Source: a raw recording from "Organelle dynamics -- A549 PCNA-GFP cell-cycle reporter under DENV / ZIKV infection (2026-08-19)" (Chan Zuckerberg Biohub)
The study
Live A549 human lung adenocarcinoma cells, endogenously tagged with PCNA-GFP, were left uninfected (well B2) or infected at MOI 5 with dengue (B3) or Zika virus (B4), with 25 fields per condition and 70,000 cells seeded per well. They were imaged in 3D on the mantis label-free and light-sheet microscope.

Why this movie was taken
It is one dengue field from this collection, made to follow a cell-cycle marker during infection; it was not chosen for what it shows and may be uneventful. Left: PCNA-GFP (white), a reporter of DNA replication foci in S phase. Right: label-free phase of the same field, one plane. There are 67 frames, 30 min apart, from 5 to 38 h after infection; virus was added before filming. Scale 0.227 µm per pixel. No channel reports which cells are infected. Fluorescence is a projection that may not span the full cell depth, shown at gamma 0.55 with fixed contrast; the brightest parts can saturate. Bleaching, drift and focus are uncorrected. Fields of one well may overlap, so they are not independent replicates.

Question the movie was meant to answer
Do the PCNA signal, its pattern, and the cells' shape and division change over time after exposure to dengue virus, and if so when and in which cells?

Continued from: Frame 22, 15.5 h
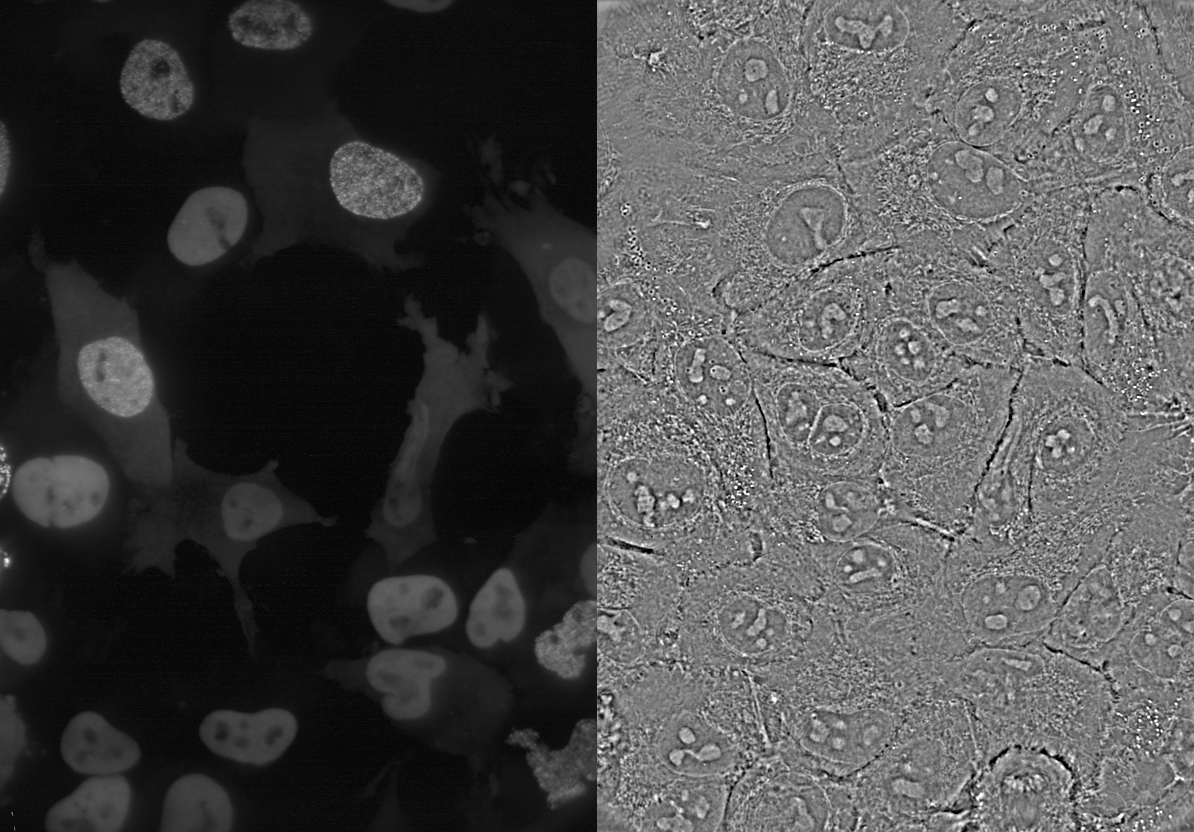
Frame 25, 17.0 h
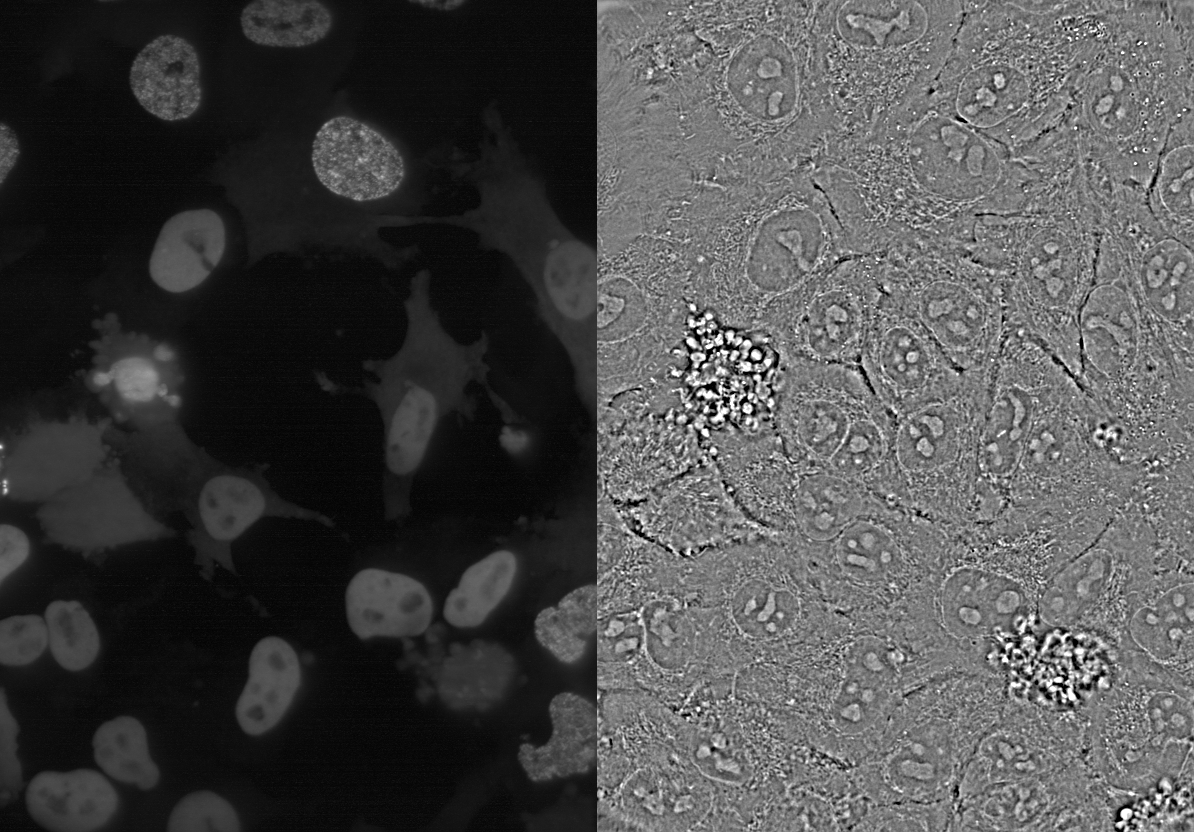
The layer now loses cells to what looks like apoptosis while mitosis continues beside them. The lower-right cell with a lobed, focus-free nucleus, one of the two daughters born at 11.5 h, collapses into blebs by 16.0 h, about 4.5 h into G1. One of the cytoplasm-rich cells, still speckled with S-phase foci at 16.5 h, is a blebbing mass around a shrunken, bright nucleus at 17.0 h. Shrinkage and fragmentation within 30 min fit caspase-driven contraction and nuclear condensation, though no caspase marker confirms it. Dengue can kill A549 cells, but infection status is unknown. Uninfected reporter cells filmed the same way do not die like this, so light damage alone is an unlikely cause.

Beside the second dying cell, the left-edge nucleus that left S phase at 7.0 h becomes indented at 16.0 h. By 16.5 h PCNA fills its rounded body, crossed by a faint dark band that is probably the metaphase plate, and two spreading daughters follow at 17.0 h. Its G2 lasted about 9 h, far longer than the central cell's, yet still ended in division. The unlabelled lower-edge metaphase cell leaves two nuclei, and the squeezed central daughter's nucleus relaxes to an oval.

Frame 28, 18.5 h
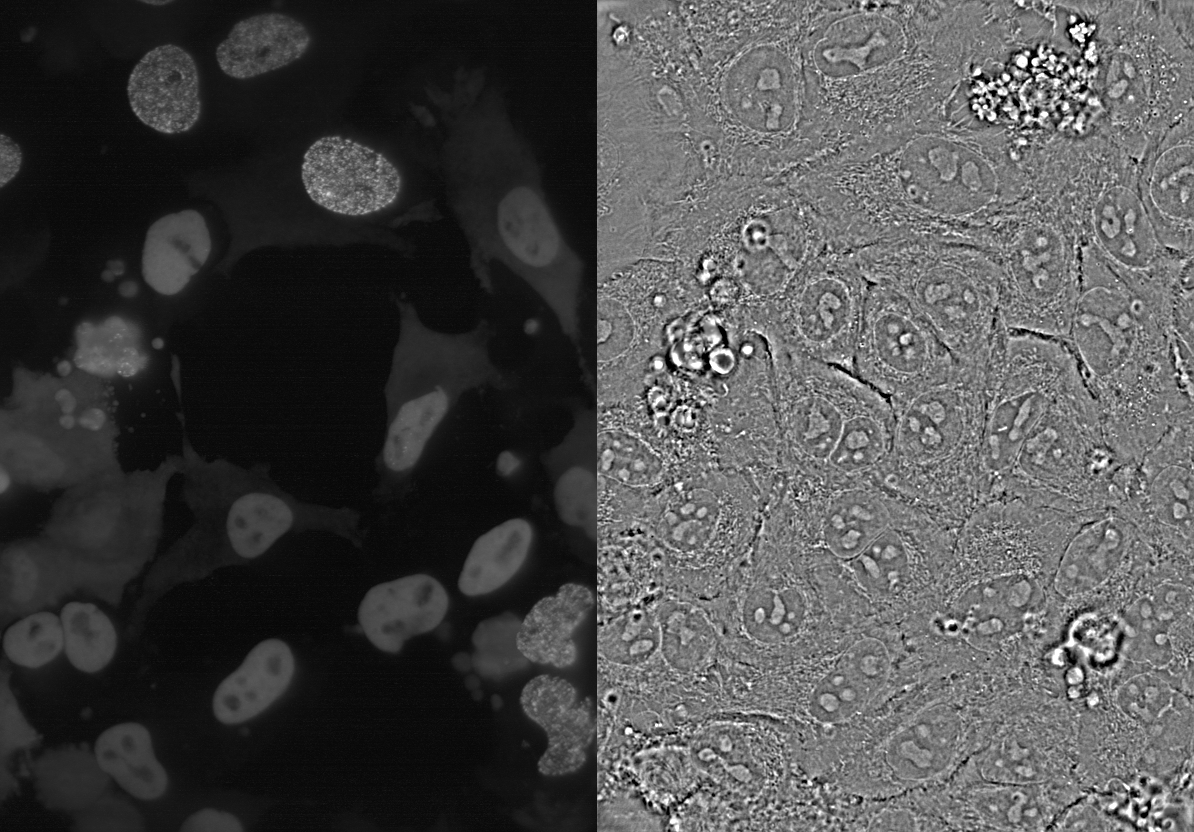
Apoptosis-like death advances and spreads while neighbours keep cycling. In the formerly cytoplasm-rich cell, the shrunken, PCNA-bright nucleus is gone by 17.5 h and PCNA fills the blebbing body, probably because the nuclear barrier failed. It then sheds rounded fragments resembling apoptotic bodies. The earlier lower-right corpse also breaks into a few swollen vesicles. A third, unlabelled cell near the upper edge has an intact nucleus at 17.5 h but is blebbing by 18.0 h, so strong PCNA-GFP is not required for death. Dengue remains plausible, but infection is still unassigned.

The lower-left nucleus that lost its late-S clusters at 15.0 h indents at 17.5 h; by 18.0 h its cell is rounded with dispersed PCNA, and by 18.5 h two ruffled bodies replace it. Mitosis therefore follows a G2 of about 3 h. The daughters of the 16.5 h metaphase cell regain nucleoli by 18.0 h and slightly PCNA-enriched nuclei, consistent with early G1.

In the surviving cytoplasm-rich cell, now about 10 h into S phase, foci sharpen and line the nuclear edge, suggesting mid-to-late S.

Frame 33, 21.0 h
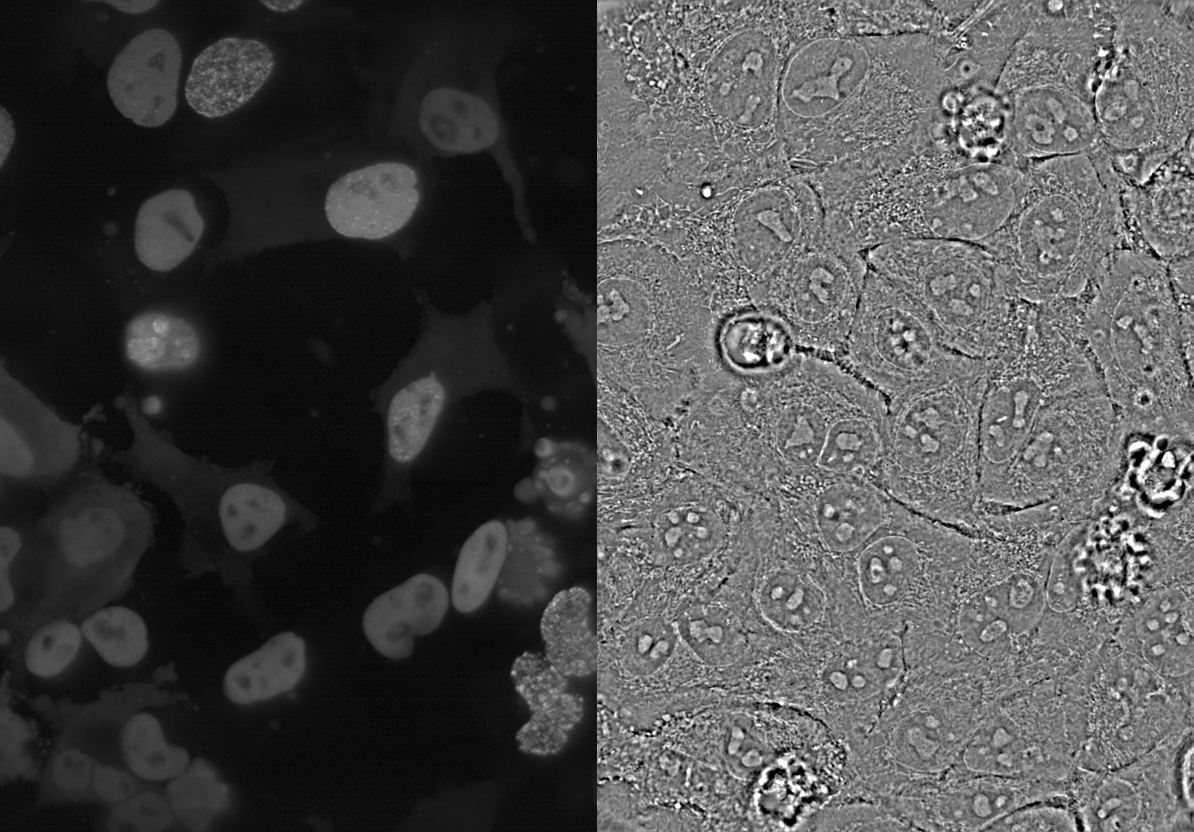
S phase ends abruptly in two cells and begins weakly in a newborn one, while apoptosis-like death recruits more of the layer. In the surviving cytoplasm-rich cell, dense PCNA foci at 19.0 h thin out and give way to a bright pool with a few dots by 20.5 h, after about 12 h of S phase. An upper-left nucleus does the same by 20.5 h after only about 9 h. Neither passes through the large, sparse clusters that marked late S here at 6.5 and 10.0 h, and that end S phase in uninfected fields, so late-replicating chromatin may have been left uncopied. A neighbouring nucleus keeps its foci. The once-squeezed central daughter gains a few foci from about 18.5 to 19.0 h, clearer by 20.5 h, so it probably entered S after roughly 6 h of G1. Its likely sister remains smooth.

A right-edge cell with an intact nucleus at 19.0 h blebs by 19.5 h, and another mass blebs at the lower edge from about 20.0 h. The dead cytoplasm-rich cell rounds up and retains PCNA, suggesting its membrane has not fully ruptured. Accumulating deaths fit dengue cytopathology, but infection remains unassigned.

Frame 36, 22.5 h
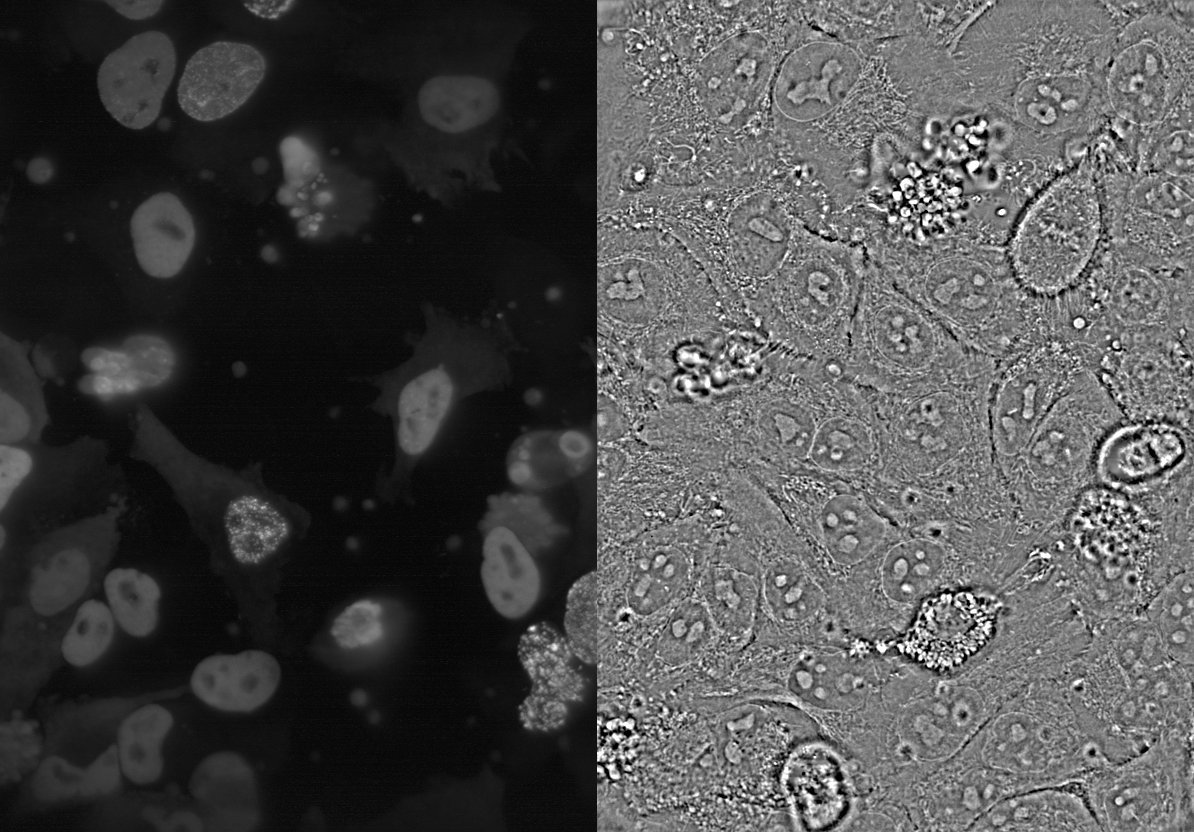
Death spreads to more reporter cells over this interval, but S-phase entry and division have not stopped. The surviving cytoplasm-rich cell, which left S phase by 20.5 h without late-S clusters, still has an intact nucleus at 21.5 h and has broken into PCNA-rich blebs by 22.0 h, with no mitosis. It dies about 5 h after its possible sister, at a different cycle stage, so a single S-phase trigger seems unlikely. A lower-right cell with a lobed, focus-free nucleus follows, shrinking into a granular body around a small, bright nucleus by 22.5 h.

The rounded central daughter abruptly forms dense foci at 22.5 h, probably loading clamps at S-phase entry after 10 h of G1, although its nucleus also contracts, so stress is possible. The once-squeezed daughter's weak foci fade by 22.0 h while neighbouring nuclei keep sharp ones, so its replication may be faltering. The budded nucleus's foci coarsen, consistent with later S.

One unlabelled cell at the right rounds by 22.0 h and leaves two flat nuclei by 22.5 h, a quick division. Another at the upper right rounds with retraction fibres and a plate-like bar. Infection remains unassigned.

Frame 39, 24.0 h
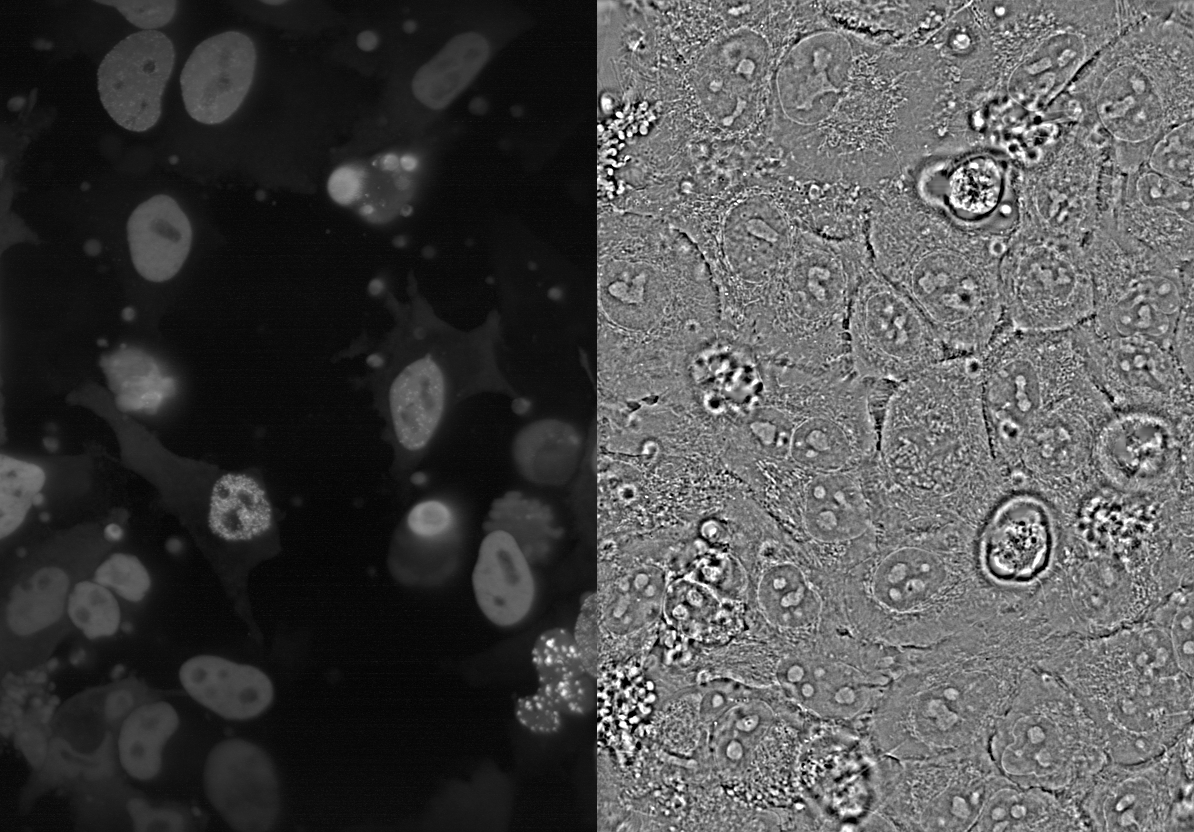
Death reaches more reporter cells while neighbours keep replicating and dividing. The lower-right cell that was shrinking at 22.5 h blebs at 23.0 h; by 23.5 h it is a smooth, rounded body with a compact, PCNA-bright remnant at one edge. Its surface blebs have probably merged or swollen late in apoptosis, as the retained PCNA suggests it has not fully lysed. Two adjacent lower-left nuclei stay smooth through 23.5 h, then contract together at 24.0 h as blebs surround them, probably starting the same process.

The rounded central daughter keeps dense foci for 1.5 h as its nucleus rounds out and its body stays spread, favouring S phase over stress. Its once-squeezed likely sister regains foci by 24.0 h, so its clamp loading is weak and intermittent. The speckled upper-left nucleus becomes smooth by 23.0 h without passing through large clusters, so it is the third nucleus here to leave S phase early. The budded nucleus, by contrast, gathers fewer, larger late-S foci in the usual way. The unlabelled mitotic cell divides by 23.0 h and its daughters flatten. Infection remains unassigned.

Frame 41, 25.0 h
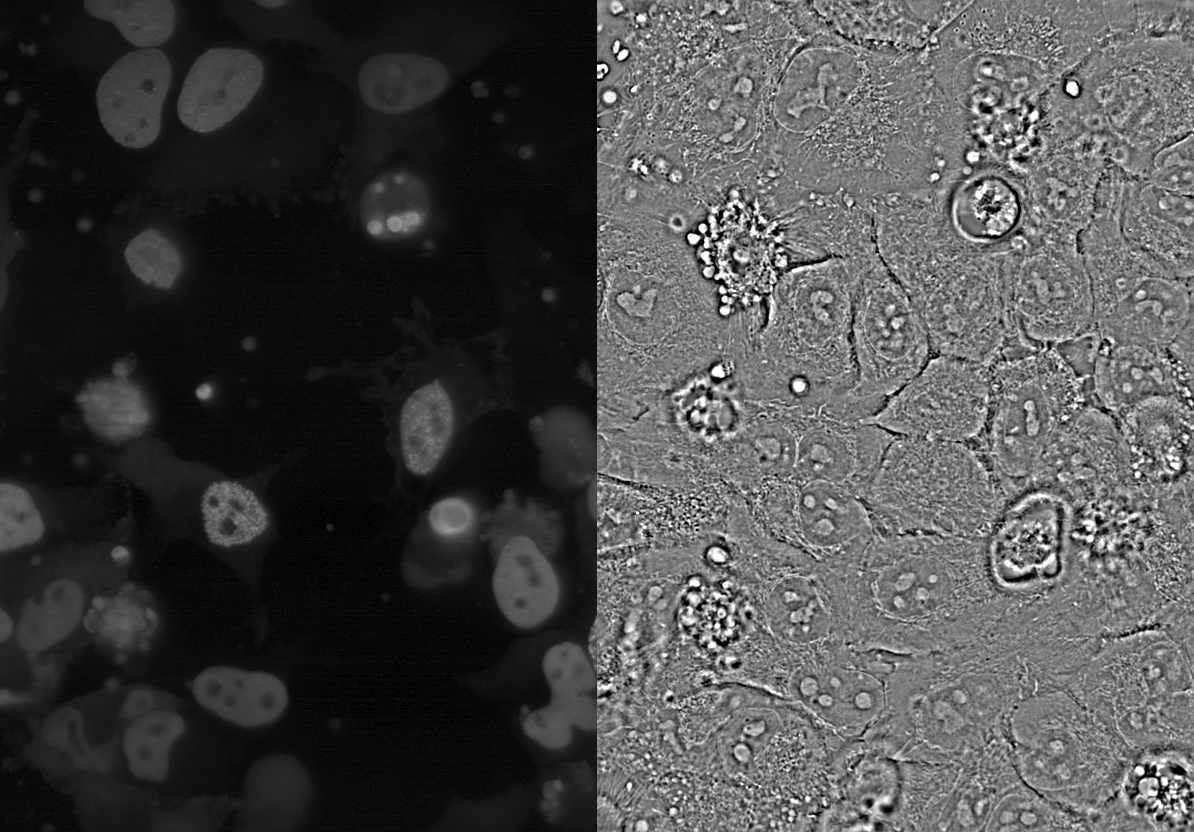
Death, S-phase exit and division all run side by side in this hour, so the layer is dying cell by cell while its neighbours keep cycling. The left-hand cell with a smooth, focus-free nucleus still looks normal at 24.5 h, having shown no S-phase foci or division in 19.5 h of filming. By 25.0 h its nucleus has shrunk and lost its nucleolar shadow, and the body has contracted into blebs, consistent with apoptosis in a non-cycling cell. The two contracted lower-left nuclei give way by 24.5 h to a single blebbing body with PCNA throughout, suggesting nuclear barrier failure; they probably shared one binucleate cell.

The budded nucleus loses its large late-S foci between 24.0 and 24.5 h and stays smooth, as expected when clamps unload at G2 entry. Its S phase, begun at 10.0 h, took about 14.5 h, within the uninfected range. An unlabelled central cell, with indistinct nucleoli at 24.0 h, shows parallel chromosome bars suggesting anaphase at 24.5 h and two flattening daughters at 25.0 h. The rounded central daughter keeps its foci, further supporting S phase. Infection remains unassigned.

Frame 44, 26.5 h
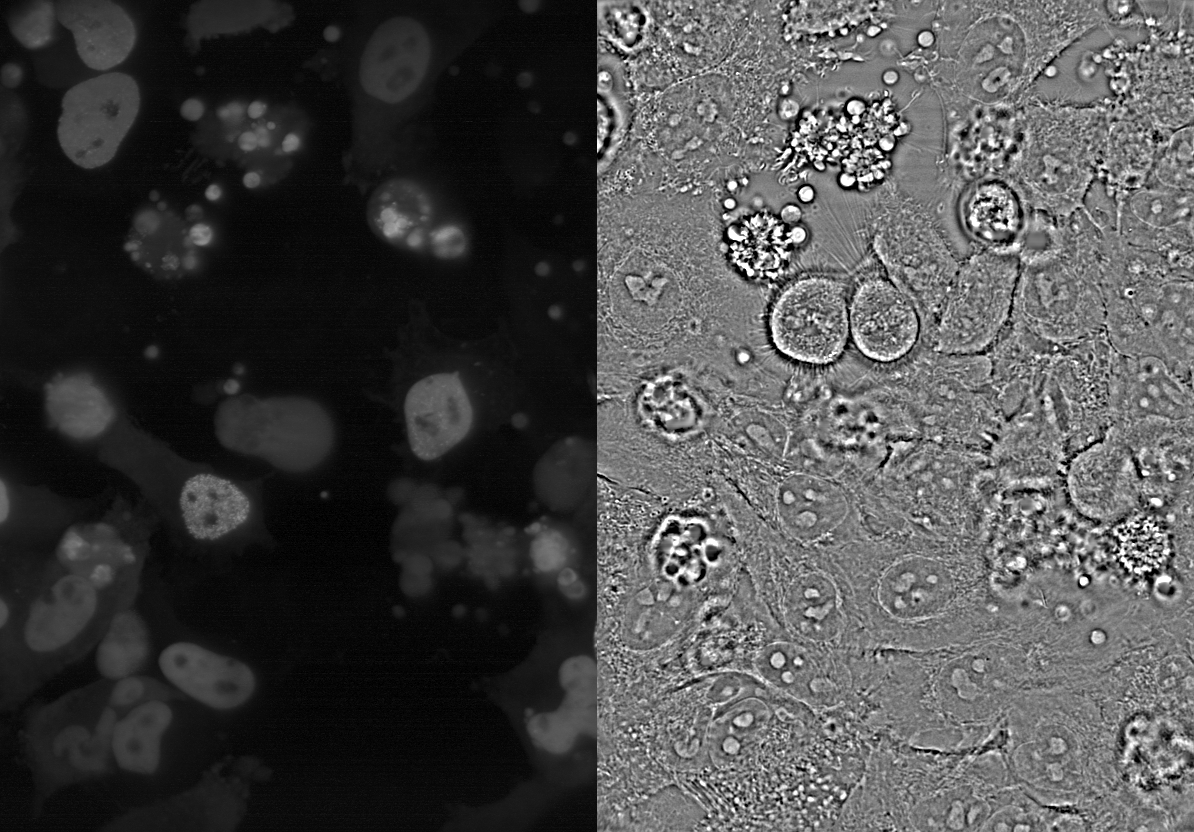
Death now opens gaps in the layer and claims two more reporter cells, both with focus-free nuclei, while unlabelled neighbours keep rounding and dividing. The upper-left cell that left S phase early at 23.0 h blebs at 25.5 h around a still-intact nucleus; by 26.0 h PCNA lies in separate bright vesicles, and bare substrate surrounds the retracted body. A right-hand cell goes from a smooth oval nucleus at 25.5 h to a shrunken blebbing mass at 26.0 h. It is the remaining daughter of the 11.5 h division, so it dies about 14.5 h after birth without ever forming foci, 10 h after its sister. An older corpse with a compact PCNA-bright remnant loses its smooth outline by 25.5 h and then most of its signal, probably by secondary lysis.

Two adjacent unlabelled cells, spread at 26.0 h, are round with retraction fibres at 26.5 h, probably entering mitosis together, although no plate is visible. A nearby rounded cell gives way to two spreading bodies by 26.0 h, probably daughters.

The rounded central daughter stays in S phase; its likely sister's foci lose contrast. A dim PCNA-filled body appears abruptly at 26.5 h, probably a detached cell that drifted in. Infection remains unassigned.

